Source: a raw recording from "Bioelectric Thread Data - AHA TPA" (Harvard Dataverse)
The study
Fibrin threads seeded with human iPSC-derived cardiomyocytes (WTC-GCaMP6f line) are meant to carry excitation between pieces of heart tissue. Here they are stitched as sutures into an isolated, Langendorff-perfused healthy rat heart, to test delivery by suturing.

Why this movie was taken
One of repeated, non-independent trials on one heart that received three sutures in turn. Suture 2 is in place; the electrode was repositioned before this trial (site not recorded, probably the suture). The view is the left ventricle. Left: raw fluorescence, grey (inferred green camera, gamma 0.7). Right: dF/F, 0-10%, square-root scale, black-purple-orange-pale yellow, against a running 4 s resting baseline, lightly smoothed, damped in dim areas. The channel mixes GCaMP6f calcium (human cells only) with weak rat-heart di-4-ANEPPS voltage signal (1-2%, brightening on depolarisation). Eight trigger pulses: 0.53 s, then every 2.000 s; a stimulus does not imply a response. Whole recording, 0-16.38 s: 546 frames of 30 ms, averaged from 1 ms frames (about 273 distinct in this file). About 33 µm per camera pixel, enlarged 3x. Motion is uncorrected: edge or texture flicker may be movement, and glow beside tissue scattered light. Contraction-blocker use is not recorded.

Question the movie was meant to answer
Does fluorescence change in the suture or heart during pacing, where, and with what timing relative to the stimuli?

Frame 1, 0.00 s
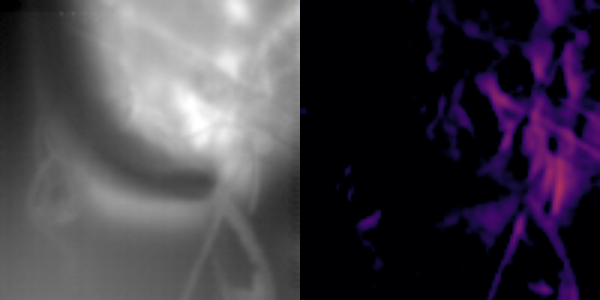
Two excitable tissues share this view: the rat left ventricle, the bright mass kept alive by coronary perfusion, and human cardiomyocytes carried on fibrin thread stitched into it. In a rat myocyte, depolarisation opens calcium channels and triggers calcium release and contraction, while gap junctions pass excitation to its neighbours; here di-4-ANEPPS reports the voltage step only weakly. The human cells use the same coupling, but their GCaMP6f reports the slower calcium rise, which in iPSC-derived cells usually lasts hundreds of milliseconds. Human cells newly sutured in have probably had no time to form junctions with the host, so a shared rhythm alone would not prove coupling. The pacing tests whether either tissue follows a pulse every 2 s.

The first pulse is still half a second away, yet the preparation is not at its resting baseline. Signal is already raised along strands at the ventricle's lower margin, strongest just above where two thread-like limbs diverge, and more faintly along those limbs beyond the heart. Human cells may be partway through a spontaneous calcium transient, since iPSC-derived cardiomyocytes often beat unpaced. The heart's own beat shifting bright edges could produce similar streaks, especially over the ventricle. One frame cannot separate these; timing across pulses should help.

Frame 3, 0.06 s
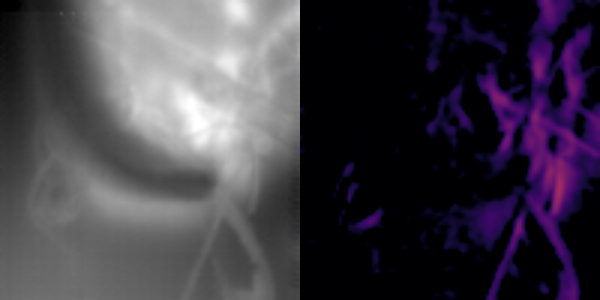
Neither tissue starts a new excitation in these 60 ms. The raised signal holds nearly steady on the strands at the ventricle's lower margin and along both thread-like limbs, still before the first pulse. The strand signal dims at most slightly. The right limb looks a little fuller, but by no more than neighbouring frames vary, and no front travels along either limb.

That steadiness fits the plateau or slow decay of a calcium transient in the human cells, where calcium is cleared by SERCA and sodium-calcium exchange over hundreds of milliseconds. It fits less well with the upstroke of a rat action potential, which takes only milliseconds locally and crosses a view this size within tens of milliseconds. A heart and thread resting slightly displaced from their baseline position would look just as steady, so calcium is not yet proven. The patch beside the limb junction swells and thins within 30 ms, probably as scattered light rather than cells. A fall back to baseline before 0.53 s would favour a spontaneous transient, though relaxing movement could also produce one.

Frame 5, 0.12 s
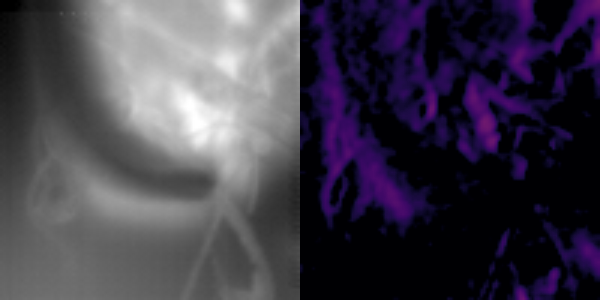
The heart moves here with a rhythm of its own, about 0.4 s before the first pulse, and carries the sutures with it. Between 0.09 and 0.12 s the strands at the ventricle's lower margin lose nearly all their raised signal, and the two limbs break into fragments. Signal appears instead along the opposite flank and around the thread-like loop beside it, which shifts slightly outward.

GCaMP6f cannot fall that fast: calcium release from the sensor and clearance by SERCA and sodium-calcium exchange usually take hundreds of milliseconds. This corrects my leaning toward a calcium plateau, because the earlier strand signal was probably mostly tissue displaced from its baseline position.

Nothing yet reports excitation of the rat wall. At 0.09 s a faint, patchy texture crosses the ventricle, but it is near noise level and the upper wall as a whole stays at baseline through 0.12 s, where di-4-ANEPPS should brighten if its myocytes had depolarised. The shift could therefore be the ventricle relaxing and refilling after an earlier, unseen beat as readily as the contraction of a new one.

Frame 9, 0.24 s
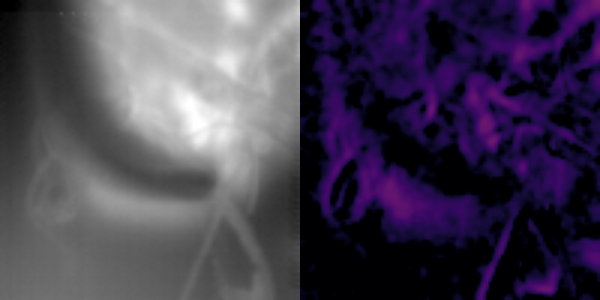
The rat ventricle probably depolarises here, about a third of a second before the first pulse, so this would be intrinsic rhythm. Between 0.15 and 0.18 s a diffuse rise fills much of the upper ventricular wall at once. It weakens by 0.21 s and is patchy again at 0.24 s. Rat ventricular action potentials are brief, usually tens of milliseconds, because strong potassium currents repolarise the cells early. A broad rise that fades this quickly suits di-4-ANEPPS better than GCaMP6f, though 30 ms frames make its duration approximate and movement could contribute.

If this is the upstroke, the shift at 0.12 s came too early to be this beat's contraction. Relaxation after an earlier beat, or an atrial pull, explains it better.

The glow below the ventricle rises and fades with the wall, probably scattered light plus movement. The left limb brightens too, but it dims little by 0.24 s. Calcium in human cells remains possible, but displacement explains so narrow a streak equally well.

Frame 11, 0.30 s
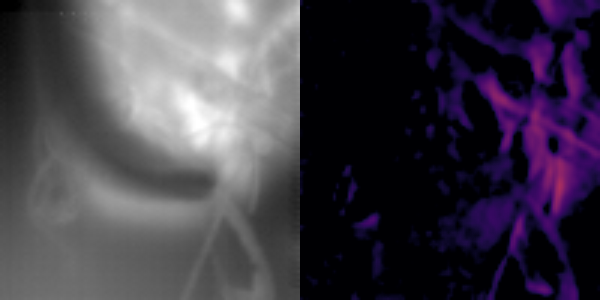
The ventricle probably passes from excitation into shortening here, still 0.23 s before the first pulse. The diffuse rise over the wall and the glow below it have mostly faded by 0.27 s, and by 0.30 s most of the wall is at or below baseline. Over the same frames, signal builds on the strands at the lower margin, across nearby surface strands and along both limbs.

Rat myocytes repolarise early, while calcium released from their stores is still driving force, so peak shortening follows the voltage upstroke by several tens of milliseconds. That order fits here, though movement could also contribute to the wall's fading.

The strand pattern resembles that at 0.00–0.06 s, which would make the 0.12 s shift relaxation from a previous beat. A cycle of about a third of a second, roughly 180 beats per minute, is plausible for an unpaced perfused rat heart, but one repeat cannot establish it. Human-cell calcium could rise this quickly, yet the strands' earlier abrupt loss of signal favours displacement.

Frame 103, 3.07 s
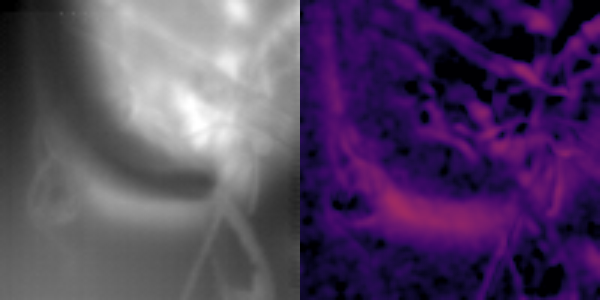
Between the first and third pulses the rat ventricle keeps its own rhythm, and a small cell group in the wall probably fires once. The upper wall brightens every 0.34 s, about 178 beats per minute, and each rise fades within about 60 ms, as di-4-ANEPPS should after a brief rat action potential. One beat coincides with the first pulse and another trails the second by about 30 ms, but neither pulse alters the interval.

The lower-margin strands shift before the wall brightens at 2.89 s, reverse after it, and return to their pattern by 3.07 s. That order supports my 0.30 s reading: the return is probably shortening, and the earlier shift relaxation and refilling. Displacement of only about 10 µm suggests that contraction is mostly suppressed.

A compact wall spot, distinct from the moving strands, brightens from about 1.7 s, peaks near 1.9 s and fades by about 2.4 s. That slow course suits GCaMP6f in human cells, perhaps on buried thread. Starting 1.2 s after the first pulse, it looks spontaneous, though a local optical change remains possible. Neither thread limb fires, and the glow below the ventricle climbs over many beats without a step at either pulse.

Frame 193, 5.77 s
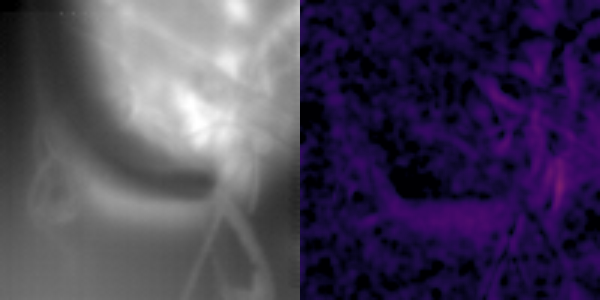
The ventricle changes posture here while its electrical rhythm runs on. From about 3.3 to 3.7 s the flank and the glow below the ventricle, which had built up over many beats, drop below baseline, and the strands jump to a new position. Beat-to-beat movement shrinks until about 4.2 s, yet the upper wall still brightens on schedule at 3.57, 3.90 and 4.26 s. The heart therefore did not pause: excitation continued while position or filling changed, perhaps as fluid drained from or around it.

This argues against GCaMP6f clearance as the cause of the glow's fall, because flank, strands and glow change together and no thread segment fires.

The third pulse at 4.53 s falls inside the running cycle. The next wall rise comes at 4.60 s, where the ventricle's own rhythm would place it, so pacing still does not set the beat.

The beat at 5.47–5.77 s follows the usual order: strands shift from 5.53 s, the wall brightens at 5.59–5.62 s, then the strands return. The early shift is probably the previous beat's relaxation, so it does not count against di-4-ANEPPS reporting the upstroke. Neither thread limb shows a sustained calcium signal.

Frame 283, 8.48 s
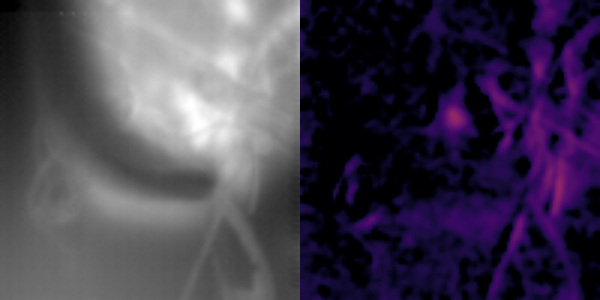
A small group of human cardiomyocytes probably fires a slow calcium transient late in the interval after the fourth pulse. A compact patch in the ventricular wall, about 0.15–0.2 mm across at half height, starts to brighten near 7.75 s, reaches a plateau by about 8.1 s and has lost almost half its height by 8.48 s. It lies roughly 0.3 mm from the spot that lit at 1.9 s.

Displacement explains this poorly, because neighbouring strands shift, the wall brightens at 8.30–8.33 s, and the strands return by 8.48 s, while the patch barely follows. GCaMP6f in cells on buried thread, blurred by scattering, would fit; the slow rise of about 0.3 s may mean that cells fire in succession. However, no thread is visible there, so a local optical change remains possible.

The onset comes 1.2 s after the pulse at 6.53 s, so the patch more likely reflects spontaneous activity than a prompt response. The rat ventricle keeps its 0.34 s cycle across that pulse, and neither thread limb responds to it. The flank and glow build slowly over these beats, as before the posture change near 3.5 s.

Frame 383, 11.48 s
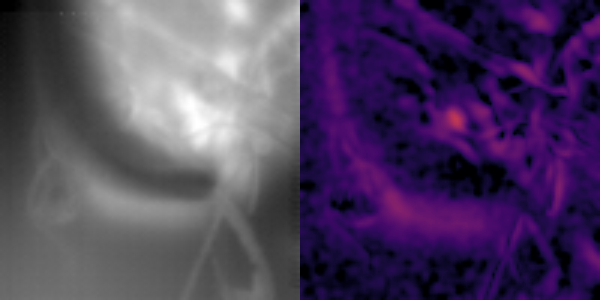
The same wall patch probably fires a second calcium transient, while the rat ventricle keeps its own 0.34 s cycle. The first transient is back near baseline by about 9 s, and the fifth pulse at 8.53 s, falling during its decay, does not renew it. The second climbs steeply from about 11.0 s, half a second after the sixth pulse, and holds a plateau through the heartbeat at 11.33–11.36 s to 11.48 s.

Separate rises about 3.2 s apart at one fixed place fit repeated spontaneous firing better than a lasting tissue change. The rate is close to that of small human engineered tissues newly implanted in rabbit heart, about 0.34 Hz before implantation (PMC12477673). The delays, 1.2 s after the fourth pulse and 0.5 s after the sixth, show no fixed link to pacing.

The glow along the flank and below the ventricle is probably not calcium. It builds gradually over the beats from about 9.9 s, surges with each one, and is falling by 11.48 s as the strands shift position, much as it did just before 3.5 s. That suits slow change in filling or posture. Neither thread limb fires after either pulse.

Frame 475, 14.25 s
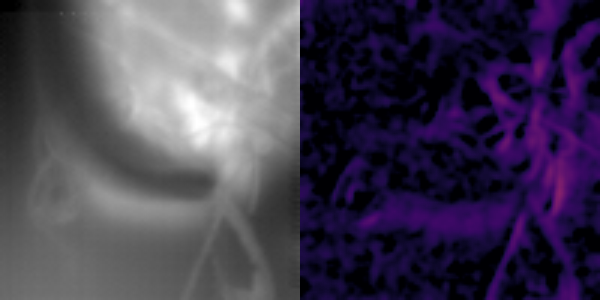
The ventricle repeats its posture change without losing its beat, and the wall patch completes its calcium transient. From about 11.5 to 11.8 s the flank and glow fall below baseline and the strands jump, as they did near 3.5 s, about 8 s earlier. Movement is damped for about half a second, but the upper wall still brightens at 11.65, 11.98 and 12.34 s, so excitation continued. A slow mechanical cycle, such as fluid filling and draining, fits this better than an electrical pause.

The patch falls to half its height by 11.8 s and is at baseline by about 12.1 s, giving a transient of roughly a second that barely follows the heart's jump. That favours calcium in a fixed cell group, though a local optical change is not excluded. The seventh pulse at 12.53 s evokes no rise in the patch or either thread limb, and the rat rhythm passes through it without resetting.

At 13.99–14.02 s the wall brightens, fading by 14.08 s, and the lower-margin strands return by 14.25 s. The shift before the wall's rise is again probably relaxation from the previous beat. The glow ends well below its 11.48 s level because posture has changed.

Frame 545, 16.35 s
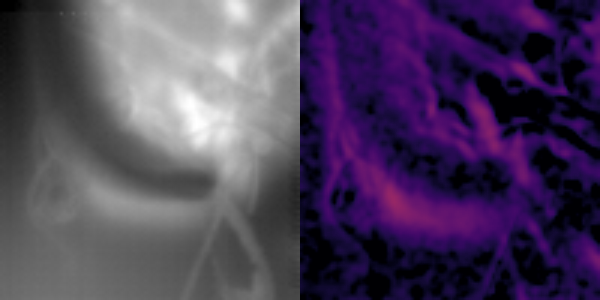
The wall patch fires a third time, and its timing argues against the pulse as the trigger. It is clearly brightening by 14.44 s, before the eighth pulse at 14.53 s, peaks near 14.9 s and has largely faded by 15.6 s. This comes about 3.5 s after the previous peak. Human cells firing spontaneously, probably on buried thread, remain the best explanation, although the movie does not identify the cells.

The rat ventricle ends the recording on its own rhythm. A beat about 0.16 s after the pulse comes when its own cycle predicts. The upper wall brightens again at 16.05 s, fades within about 60 ms, and starts to rise at 16.35 s, still near 0.34 s apart. The strands move in the same order, reversing after the wall brightens.

The heart's posture is shifting again: surface strands stay raised beside dark bands, and the flank and glow climb over successive beats, as before the earlier jumps. A running baseline cut short at the end could exaggerate this. The climb contradicts a GCaMP6f decay linked to pacing, since the same delay after the seventh pulse was dimmer. Neither thread limb fires after the eighth pulse, so capture of either tissue remains undemonstrated.

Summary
The rat ventricle beat on its own pacemaker throughout, about every 0.34 s (178 per minute), from before the first pulse. In rat myocytes, depolarisation triggers calcium release and shortening, and gap junctions spread excitation. Each beat brought a wall-wide rise of about 1% that faded within about 60 ms, probably di-4-ANEPPS reporting the action potential. Displacement reversed as the wall brightened, so the strand shift before each rise was probably the previous beat's relaxation. Movement was only about 10 µm, suggesting that contraction was mostly suppressed.

A compact wall patch probably held human cells. It rose and fell three times, peaking near 8.2, 11.4 and 14.9 s, each time for about a second; another spot 0.3 mm away did so once, near 1.9 s.

The glow below the ventricle built over many beats, collapsed near 3.5 and 11.6 s with a jump in posture, then recovered. It was not a pulse-linked calcium signal.

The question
Yes, fluorescence changes, but not in step with the stimuli. The ventricle's rises slip steadily against the pulses, from under 10 ms after the first to about 160 ms after the eighth, without a reset, which argues against ventricular capture.

The wall patch began about 1.2 s after the fourth pulse, 0.5 s after the sixth and just before the eighth, so it was probably spontaneous. The second spot began about 1.2 s after the first pulse.

Neither thread limb fired after any of the eight pulses; its signal stayed within the heartbeat's movement, below about 0.5%. In other trials of this suture one limb gave transients near 20%, also at variable delays and once without pacing, so a similar response would have been seen here. Cells hidden from view could still have responded.

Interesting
1. The posture jump recurs about 8 s apart while wall excitation continues on schedule, so the heart did not pause. Similar jumps occur in an unpaced trial, which argues against the electrode as cause. Fluid filling and draining, or the perfusion apparatus, are guesses. I am confident of the dissociation, unsure of the cause. Left-ventricular pressure and perfusion flow would test it.

2. The patch's intervals of about 3.2–3.5 s resemble the spontaneous rate of small human engineered tissues, 0.34 Hz before implantation in rabbit heart (PMC12477673). Confidence that this is calcium in human cells is moderate: it barely follows the heart's movement, but no thread is visible there. Human-specific staining of that site would help.

3. Six heartbeats nearly fill one pulse interval. Near-matching rates can imitate coupling over a few pulses; here the slip exposes the coincidence. Acute implants can also entrain intermittently, perhaps through electric fields rather than junctions (PMC12477673). Pacing at several unrelated intervals, with a human-cell-free thread as control, would separate coincidence from capture.

